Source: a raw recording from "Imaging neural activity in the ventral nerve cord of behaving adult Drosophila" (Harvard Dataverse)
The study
The authors open the dorsal thorax of adult flies to image nerve cord and neck connective neurons by two-photon microscopy while the fly moves its legs on an air-supported ball.

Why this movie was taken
It is one whole trial of many, collected to assess the functional properties of these neurons, which run from nerve cord to brain; earlier activation experiments implicated them in backward walking. Genotype MAN>GCaMP6s; tdTomato, adult female. Left: x-z cross-section of the neck connective; a dorsal and a ventral axon pair are labelled, but spots are not individually identified. Cyan: GCaMP6s (calcium); red: tdTomato (activity-independent); white: both. Changes shared by both colours suggest tissue motion, which is not corrected. 0.104 µm/px horizontally; depth scale and fly's left/right unknown. Each frame averages two scans, smoothed, with fixed contrast. Right: infrared side view, one snapshot per frame, so steps and walking direction are unresolved; yellow marks pixels that moved during the frame; black where video is missing. 300 frames, 0.821 s apart, 0-245.4 s. Air puffs at 66.4, 69.8, 75.4 and 147.5 s; behaviour is otherwise spontaneous. No control group.

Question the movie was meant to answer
Does calcium in these axons change over the trial, and how do any changes relate to the fly's movements?

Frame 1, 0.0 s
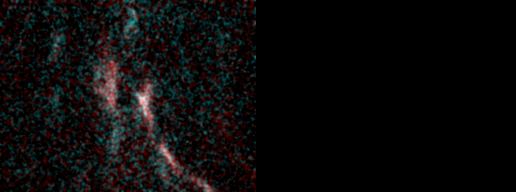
Moonwalker ascending neurons carry signals from the ventral nerve cord, where the leg circuits lie, up through the neck connective to the brain. Earlier activation experiments tied them to backward walking, but driving a neuron does not show when it is normally active, or whether it commands, accompanies or reports movement. When spikes invade an axon, voltage-gated channels admit calcium, which binds GCaMP6s and brightens it; this sensor rises and decays slowly, over roughly a second or more, so it reports bouts of activity rather than single spikes. tdTomato in the same axons ignores calcium, so a GCaMP6s rise without a matching tdTomato rise is the best sign of firing. The trial asks whether such rises accompany spontaneous movement or the later air puffs.

At the start the axons show no clear sign of strong activity, although one frame cannot establish a baseline. The two most distinct labelled profiles, and the thin process slanting away below one of them, are at least as strong in tdTomato as in GCaMP6s, which probably means modest resting calcium. Fainter patches where GCaMP6s predominates are close to the noise and cannot be assigned to the dorsal or ventral pair. Behavioural video is missing here, so whether the fly is resting or moving is unknown.

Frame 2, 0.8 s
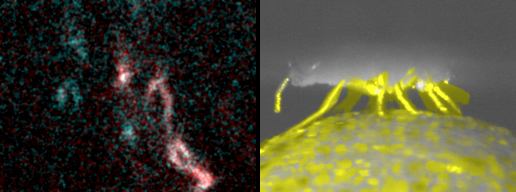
The fly is moving its legs and turning the ball, while its ascending axons give no convincing sign of a calcium rise. Motion is marked along most of the legs, in the gaps beside them that they swept through, and on the texture across much of the ball. This fits walking, but forward, backward and turning cannot be told apart.

The labelled axon profiles have changed position and shape, and the slanting process now looks thicker and looped. tdTomato brightens there at least as much as GCaMP6s, so the change is best explained by tissue moving through the imaging plane. Leg and body effort probably deforms the opened thorax and tugs on the connective. The GCaMP6s-dominated patches have also shifted but remain faint.

Leg movement in itself therefore does not produce an obvious response here, although a small or delayed one could be hidden by the displacement. Because the fly is already active, the opening frame may not represent rest.

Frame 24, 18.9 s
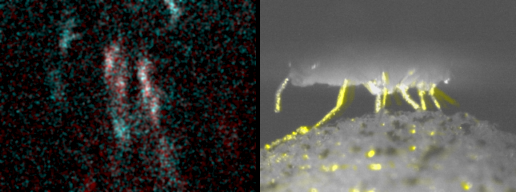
The fly keeps its legs working and the ball turning for most of this interval, pausing briefly near 14.8 s, then nearly stops. By 18.9 s motion is largely confined to the legs, with only scattered specks on the ball, so the fly is shifting its legs without clearly walking.

Its ascending axons probably fire modestly early in this walking. In both main profiles GCaMP6s climbs from about 0.7 to about 1.0 of tdTomato by 6.6 to 8.2 s, stays mostly raised to about 11.5 s, and is back near 0.65 by 15.6 s. At 7.4 s tdTomato is brighter than usual too, so the axons have also moved into the plane; yet movement should not alter the balance between the fluorophores, and the change is shared and lasts several seconds. The rise ends while the fly can still walk: vigorous stepping at 15.6 to 17.2 s leaves the axons tdTomato-dominated. Sustained walking therefore does not obviously drive these neurons strongly here.

The slanting process comes and goes, returning near 14.0 to 15.6 s, in both fluorophores, as expected if leg effort moves tissue through the imaging plane. The GCaMP6s-dominated patches recur during walking and near-stillness, so they are probably real structures rather than noise, as I first suspected; they could be axons with little tdTomato, or autofluorescent tissue.

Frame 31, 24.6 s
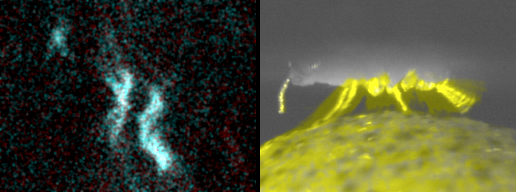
The two main ascending axons have probably just fired a strong burst, the first strong calcium rise of the trial. The fly is almost still from 19.7 to 22.2 s, moving little beyond one group of legs, and both axons stay tdTomato-dominated, which fits low resting calcium. By 23.0 s all the visible legs are working and the ball is turning, yet the axons still look as they did at rest. Their GCaMP6s gains on tdTomato at 23.8 s, then surges by 24.6 s to well over twice its usual share in both, as the ball smears with fast rotation.

The axons also shift and kink, but displacement alone should brighten both fluorophores, and tdTomato does not rise to match. The outlying GCaMP6s patch does not show a comparable surge, so it probably does not belong to these responding axons.

Calcium thus becomes evident after movement starts, although slow GCaMP6s could hide earlier spikes. Because earlier walking drew no such surge, the neurons probably report something more specific, perhaps speed, effort or backward stepping.

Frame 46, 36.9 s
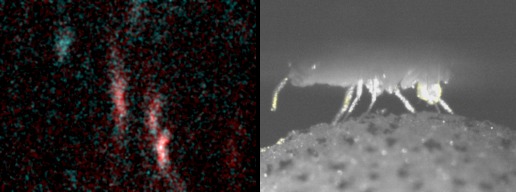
The ascending axons' calcium burst ends while the fly is still walking, so these neurons are not simply active whenever it walks. At 26.3 s GCaMP6s still predominates in the axons, although movement has bent them sharply. By 28.7 s tdTomato has largely caught up, and the spot bright in both fluorophores suggests tissue shifting into the plane rather than new firing. This decline over a few seconds fits calcium clearance plus slow sensor decay after firing has dropped.

The ball smears again at 32.8 s, with most legs moving, yet no second surge follows. That weakens my suggestion that the neurons report speed, leaving a specific movement, its onset or its direction as possibilities.

By 36.9 s the fly has almost stopped, with only faint leg motion, and tdTomato clearly dominates the axons. They look more mixed during the preceding walking, so weak walking-related activity may persist, but displacement makes this uncertain. The outlying GCaMP6s patch persists throughout, again behaving independently of the two axons.

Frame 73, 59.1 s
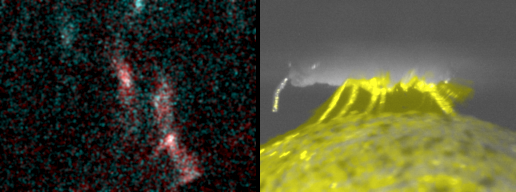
The ascending axons fire again, in a shorter and weaker burst than that near 24.6 s. The fly has been almost still, then starts walking by 46.8 s; the axons stay tdTomato-dominated at first, and at 49.2 s GCaMP6s overtakes tdTomato in both, reaching nearly twice its usual share. At 50.1 s both axons lie straight and well defined with tdTomato undimmed, yet GCaMP6s still leads, so displacement is a poor explanation. As near 24.6 s, the joint rise appears a second or two after walking resumes, which keeps a link to some restarts possible.

The ball stops by 50.9 s and GCaMP6s falls over the next second or two. At 51.7 s, when the fly moves mainly a cluster of legs at one end of its body, perhaps grooming, the still-mixed axons therefore probably carry residual calcium rather than new firing.

The restarts at 40.2 and 55.0 s bring no such rise. All the visible legs work and the ball smears at 41.0, 47.6, 55.8 and 59.1 s while tdTomato matches or exceeds GCaMP6s in both main axons. Neither vigorous stepping nor restarting is thus enough to drive strong firing.

A GCaMP6s-dominated patch recurs just below one axon, and another at the field's edge comes and goes; neither can be assigned to these neurons. By 59.1 s both axons are bent and displaced, in both fluorophores, consistent with leg effort pulling on the connective.

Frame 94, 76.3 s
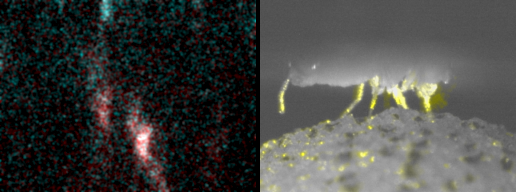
The three air puffs arrive without any visible burst in the ascending axons, so a sudden air current alone seems insufficient to drive strong firing. At 67.3, 70.6 and 76.3 s, about a second after each puff, tdTomato still exceeds GCaMP6s in both main axons, and their balance stays flat in between. A weak or late response to the third puff is not excluded.

A slender structure hanging at one end of the body swings around the times of the puffs, which suggests that the air reached the fly, although it can also be moved by the fly itself. The fly is almost still at 62.4 s but already walking by 64.8 s, and still walking just after the first puff. It then pauses for a moment at 68.9 s, moving mainly legs near one end of its body, and is walking hard again at 69.8 s, as the second puff arrives; whether the puff prompted that restart cannot be told from one case. After the third, the ball nearly stops and the legs gather beneath the body while still moving. This could be a startle-like halt or bracing, or a spontaneous stop.

Both axons shift sharply from 75.5 s, and by 76.3 s one becomes bright in both fluorophores, as expected from tissue displacement. The GCaMP6s-dominated patches below them recur in stillness and walking, then disappear with that displacement, again arguing against a movement-linked calcium signal.

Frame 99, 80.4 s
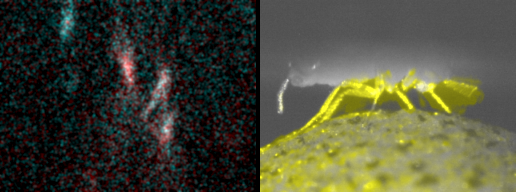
The fly holds still for a second or two after the third puff, then bursts back into walking, and its ascending axons show no clear firing in either state. At 77.1 and 78.0 s the gathered legs and the ball are virtually motionless, so this is a true halt, though one occurrence cannot show that the puff caused it. Both axons hold steady, tdTomato still strong in each, which makes a strong delayed puff response unlikely. The spot bright in both fluorophores also persists, so the gathered posture probably holds the connective displaced, rather than leg motion jostling it.

At 78.8 s the legs stride and the ball smears; both axons bend, break into segments and dim in both fluorophores as they shift through the plane. By 80.4 s one axon remains tdTomato-dominated, while segments near the other look more balanced. A small rise there is possible, but no surge like that at 24.6 s accompanies this abrupt restart, further evidence against movement onset alone as the trigger.

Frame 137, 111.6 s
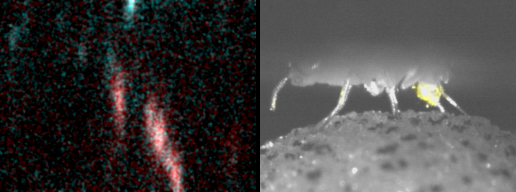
The fly alternates walking with near-stillness, and its ascending axons show no burst like that at 24.6 s. A weaker, shared rise is possible at 82.9 s, about 4 s after the fly broke its halt: GCaMP6s reaches roughly half as much again as its usual share across the two axons, more clearly in one, and falls back by 85.4 s. Both axons are broken up and dim at that moment, and GCaMP6s-rich patches lie beside them, so this is much less secure than the earlier bursts.

All the visible legs work and the ball turns at 85.4, 96.0, 101.0 and 106.7 s, while tdTomato matches or exceeds GCaMP6s along most of both axons. They bend and break up in both fluorophores, as expected if walking strains the connective.

At 91.1 and 111.6 s the ball is still and only legs near one end of the body move; at 111.6 s they bunch together, perhaps rubbing in grooming. Apart from the rise near 82.9 s, the balance of GCaMP6s to tdTomato is almost the same in walking as in near-stillness, which gives little support to weak calcium accompanying every walk. tdTomato does brighten at rest, as the straightened axons return to the plane.

A GCaMP6s-dominated patch brightens at the field's edge at 111.6 s as the usual outlying patch leaves its place. Displacement is likelier than firing, and neither can be assigned to these neurons.

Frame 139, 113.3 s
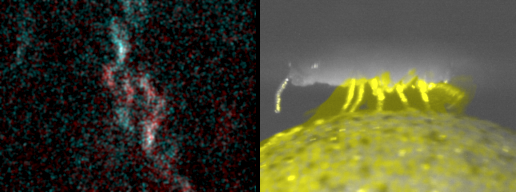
The fly breaks off its grooming-like leg movements and starts walking vigorously, but its ascending axons show at most a small calcium rise. By 112.4 s all the visible legs stride and the ball turns, and both continue at 113.3 s. The axons first kink and dim, then break into segments in both fluorophores, so the effort is again pulling the connective through the imaging plane. Their segments look more balanced than during the preceding near-stillness, mainly because tdTomato falls, which displacement alone could explain.

A bright GCaMP6s-dominated segment appears just above one axon at 113.3 s. The segments next to it keep their tdTomato, and spikes travelling along the axon should brighten those too, so it is probably the edge structure of 111.6 s pulled further into view, not local firing. Near 24.6 s the surge came a second or two after movement resumed, so a delayed response is still possible here.

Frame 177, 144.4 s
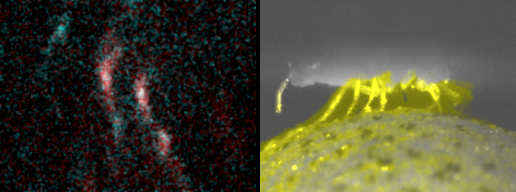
The ascending axons fire their strongest burst so far. At 114.1 s both are still tdTomato-dominated; at 114.9 s GCaMP6s surges in both, about 2 s after walking resumed, and it stays high to about 120 s, peaking near 118.2 s at almost three times its usual share. Here it floods both main profiles and the lower continuation of one, while tdTomato stays near its usual level. Displacement cannot explain this, and the joint rise suggests shared drive. The outlying patch stays faint, again behaving independently.

The GCaMP6s-rich segment of 113.3 s has gone by 114.1 s, too soon for this slow sensor if it had marked firing, so it was probably a displaced structure. GCaMP6s falls by about half in little more than a second from 119.9 s, while the ball is still turning, and the ball stops only at 122.3 s; by 123.9 s tdTomato again matches or exceeds it. Firing thus probably slackened before walking ended. A several-second plateau implies sustained firing rather than a single volley.

The slender structure at one end of the body swings widely at 114.9 and 118.2 s, as it did around the puffs. No puff was recorded here, so the fly may have jerked its body, or moving air may have gone undetected.

Vigorous walking from 128.9 to 144.4 s, apart from a brief pause near 143 s, brings no further surge. These neurons probably report rare, specific events that occur within active periods, not walking itself.

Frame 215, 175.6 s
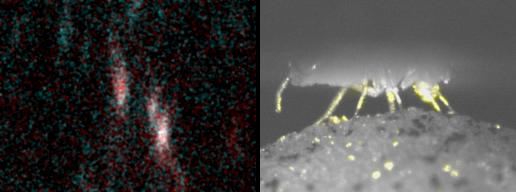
The fourth puff brings no visible burst in the ascending axons, extending the case against air current alone as a strong drive. The walking fly slackens at 147.7 to 148.5 s, with its legs drawn beneath the body, then walks vigorously again by 149.4 s. This resembles a brief version of the halt after the third puff, but may be spontaneous. tdTomato still matches or exceeds GCaMP6s along the main axons throughout. The GCaMP6s-rich stretch beneath one of them strengthens at 149.4 s, but it was already faintly present before the puff. With the upper axon showing no rise to match, it probably shifted further into the plane, though a weak local response is not excluded.

At 160.0 and 165.0 s the walking fly bends, breaks up and dims the axons in both fluorophores, again fitting strain on the connective. By 170.7 s the ball is still, only a cluster of legs moves, perhaps grooming, and both axons are straight and tdTomato-dominated. A short walk near 173 s follows, and one lower segment is bright in both fluorophores from 174.0 s and remains so at 175.6 s amid small leg movements, better explained by displacement than firing. The axons show no joint surge anywhere in this interval, so bursts remain rare.

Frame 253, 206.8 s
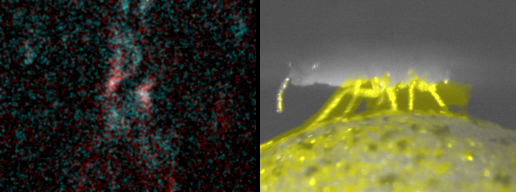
The fly walks vigorously at 180.6, 186.3, 191.2 and 196.2 s, pauses by 201.9 s, then is walking again by 206.8 s, and its ascending axons fire no new burst. During walking both axons bend, kink and break up in both fluorophores. When the ball stops and only a cluster of legs moves, they return almost to their shape and brightness at 175.6 s, including the lower segment bright in both fluorophores. The connective therefore probably deforms elastically with effort and springs back at rest, and that bright segment is better explained by its position in the plane than by firing.

A GCaMP6s-rich spot at the upper end of one axon at 180.6 s is probably the outlying patch pulled alongside, since the adjoining axon stays tdTomato-dominated.

At 206.8 s the axons dim, leaving a diffuse GCaMP6s-leaning haze around them. A small calcium rise is possible, but the fall in tdTomato points mainly to displacement, and nothing resembles the joint surge at 118.2 s.

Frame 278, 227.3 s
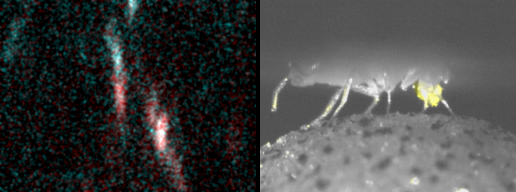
The ascending axons fire another joint burst soon after a restart, with smaller rises before and after it. At 207.7 s, during a short walk, GCaMP6s gains in both axons to about half as much again as its usual share, more in one, and declines as the ball stops. The fly is almost still at 211.8 s, with both axons tdTomato-dominated. It starts walking at 212.6 s, when the axons break up but show no calcium rise, and by 213.4 s GCaMP6s predominates along both at nearly twice its usual share. It still leads at 214.3 s, then falls by half in a second or two and is gone by 216.7 s. tdTomato stays near its usual level, and this decay fits slow GCaMP6s, so displacement alone explains it poorly.

Vigorous walking continues through that decline, so firing marks a brief phase of activity. At 221.6 s GCaMP6s rises again in both axons, more in one; they are kinked and displaced, so this is only a possible small burst.

The slender structure at one end of the body swings at 207.7, 212.6 and 220.8 s, at or just before each rise. As it also swung during the strongest burst, the neurons may respond around abrupt body movements, although its swings during puffs came without calcium.

At 224.1 and 227.3 s the fly only works a cluster of legs, perhaps grooming, with tdTomato strong again. The GCaMP6s-rich upper stretch of one axon at 227.3 s has no matching rise in the other, so displacement is likelier than firing.

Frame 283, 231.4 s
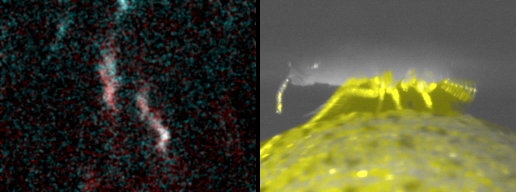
The fly drops its grooming-like leg movements, holds nearly still for a moment at 228.2 s, then launches into vigorous walking, and its ascending axons do not fire a strong burst. By 229.0 s all the visible legs stride and the ball smears, and this continues to 231.4 s. Both main axons loop, kink and straighten from moment to moment in both fluorophores, so the effort is again probably straining the connective.

GCaMP6s and tdTomato become more balanced along both axons once walking starts. A weak, shared calcium rise is possible, but tdTomato also dims, which makes the balance hard to interpret.

This abrupt restart, followed for over 2 s without a surge, shows that leaving rest is not sufficient for strong firing, although a later burst remains possible. The GCaMP6s-rich upper stretch of 227.3 s is gone by 228.2 s, faster than this sensor usually decays, supporting displacement.

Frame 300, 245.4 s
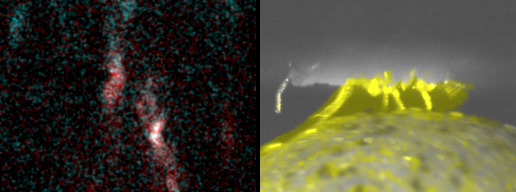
The fly walks in bouts with brief pauses through the trial's last 14 s, and its ascending axons fire no strong burst. At 236.4 s GCaMP6s leads along one edge of one axon as tdTomato dims, but the other stays faint and mixed, so displacement or a neighbouring structure explains this better than shared firing. By 238.0 s tdTomato leads again in both.

A short walk starts at 240.5 s after a pause, and at 241.3 s GCaMP6s slightly exceeds tdTomato in both axons, at about half as much again as its usual share. One axon is very dim then, the other runs into a GCaMP6s-rich stretch, and the change has gone in the next frame, faster than the decay of the clear bursts. A small burst is possible, but displacement is at least as likely, even though the slender structure at one end of the body swings widely at that moment. Its wide swing at 237.3 s came with no rise.

At 240.5 s a thin bridge joins a GCaMP6s-rich spot to the top of one axon. The patch there may thus be part of that axon rather than separate, though overlap could mimic this, and the main outlying patch's independence from the bursts argues against it.

The ball slows at 242.9 s and turns again at 245.4 s, while tdTomato stays strong in both axons. Over the trial, these neurons probably fired four clear bursts, starting near 24, 49, 115 and 213 s, each within about 2.5 s of a walking restart, but most restarts, and all the puffs, passed without one. Whether backward steps did it cannot be judged here.

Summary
Moonwalker ascending neurons carry nerve cord signals to the brain, and GCaMP6s brightens when firing lets calcium into their axons. For most of the trial tdTomato exceeded GCaMP6s in both main axons, so strong firing was rare. GCaMP6s surged jointly four times: at 24.6 s (about 2.4 times its usual ratio to tdTomato), at 49.2 s (1.9 times), from 114.9 to about 121.5 s (nearly 3 times, at 118.2 s) and at 213.4 s (1.9 times). It then fell by half in a little over a second. Weaker shared rises, near 1.5 times, came at 6.6 to 11.5, 82.9, 207.7, 221.6 and 241.3 s; several coincide with displaced or dim axons and are uncertain. No burst followed any of the four puffs, although the fly halted after the third and slackened briefly after the fourth.

Walking kinked, split and dimmed the axons in both fluorophores, and they straightened at rest. I described this as bending under strain, but tissue moving while successive depths were scanned could also distort their apparent shape. Only joint GCaMP6s rises without matching tdTomato are therefore convincing.

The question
The movie answers partly. Calcium does change: the burst from 114.9 s is the clearest evidence, 24.6 s is strong, and 49.2 and 213.4 s are weaker but shared, with slow decay. Each of the four appeared while the fly walked, about 1 to 2.5 s after it restarted from near-stillness, and none began at rest. Yet most of about twenty restarts drew no strong burst, and the rises near 24.6, 114.9 and 213.4 s declined while the ball still turned. Outside the rises, the GCaMP6s/tdTomato ratio was almost the same in walking as in near-stillness, so this trial gives no good evidence for weak calcium accompanying all walking. Other recordings found that these neurons encode pushing on the ball and backward walking more prominently than forward walking [PMC10076225]. Rare bursts within walking would fit that, but walking direction is unresolved here, so it cannot be tested, and four events cannot establish a cause.

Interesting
1. Both axons surged together each time, at irregular intervals of about 25, 66 and 99 s, and the strongest burst stayed high for several seconds. Shared input probably drives them, and I am fairly confident of the joint rises. What selects these few restarts is unknown; backward steps or pushing are candidates. Ball rotation and leg tracking alongside motion-corrected ratios, and silencing of candidate inputs, would test this.

2. A slender structure hanging at one end of the body swung widely during, or just before, most of the rises, and also around the puffs, which brought no calcium. It may show abrupt body movements, or moving air; its identity is uncertain, and it swung at 237.3 s without a rise. Confidence in a link is moderate. Faster video of the whole body with a record of air flow would separate these. The outlying GCaMP6s-rich patches, in contrast, did not follow the bursts and carried little tdTomato. They could be autofluorescent tissue or axons with unequal reporter expression; imaging flies lacking GCaMP6s, then tracing the same connective, would distinguish these.

3. After the third puff the fly gathered its legs and nearly froze, then walked vigorously, with no clear burst in these axons. A defensive halt might thus be controlled without strong activity in them. Confidence is low, since a full halt happened once. Randomised puffs and sham trials, with fast leg tracking and neuronal silencing, would test it.

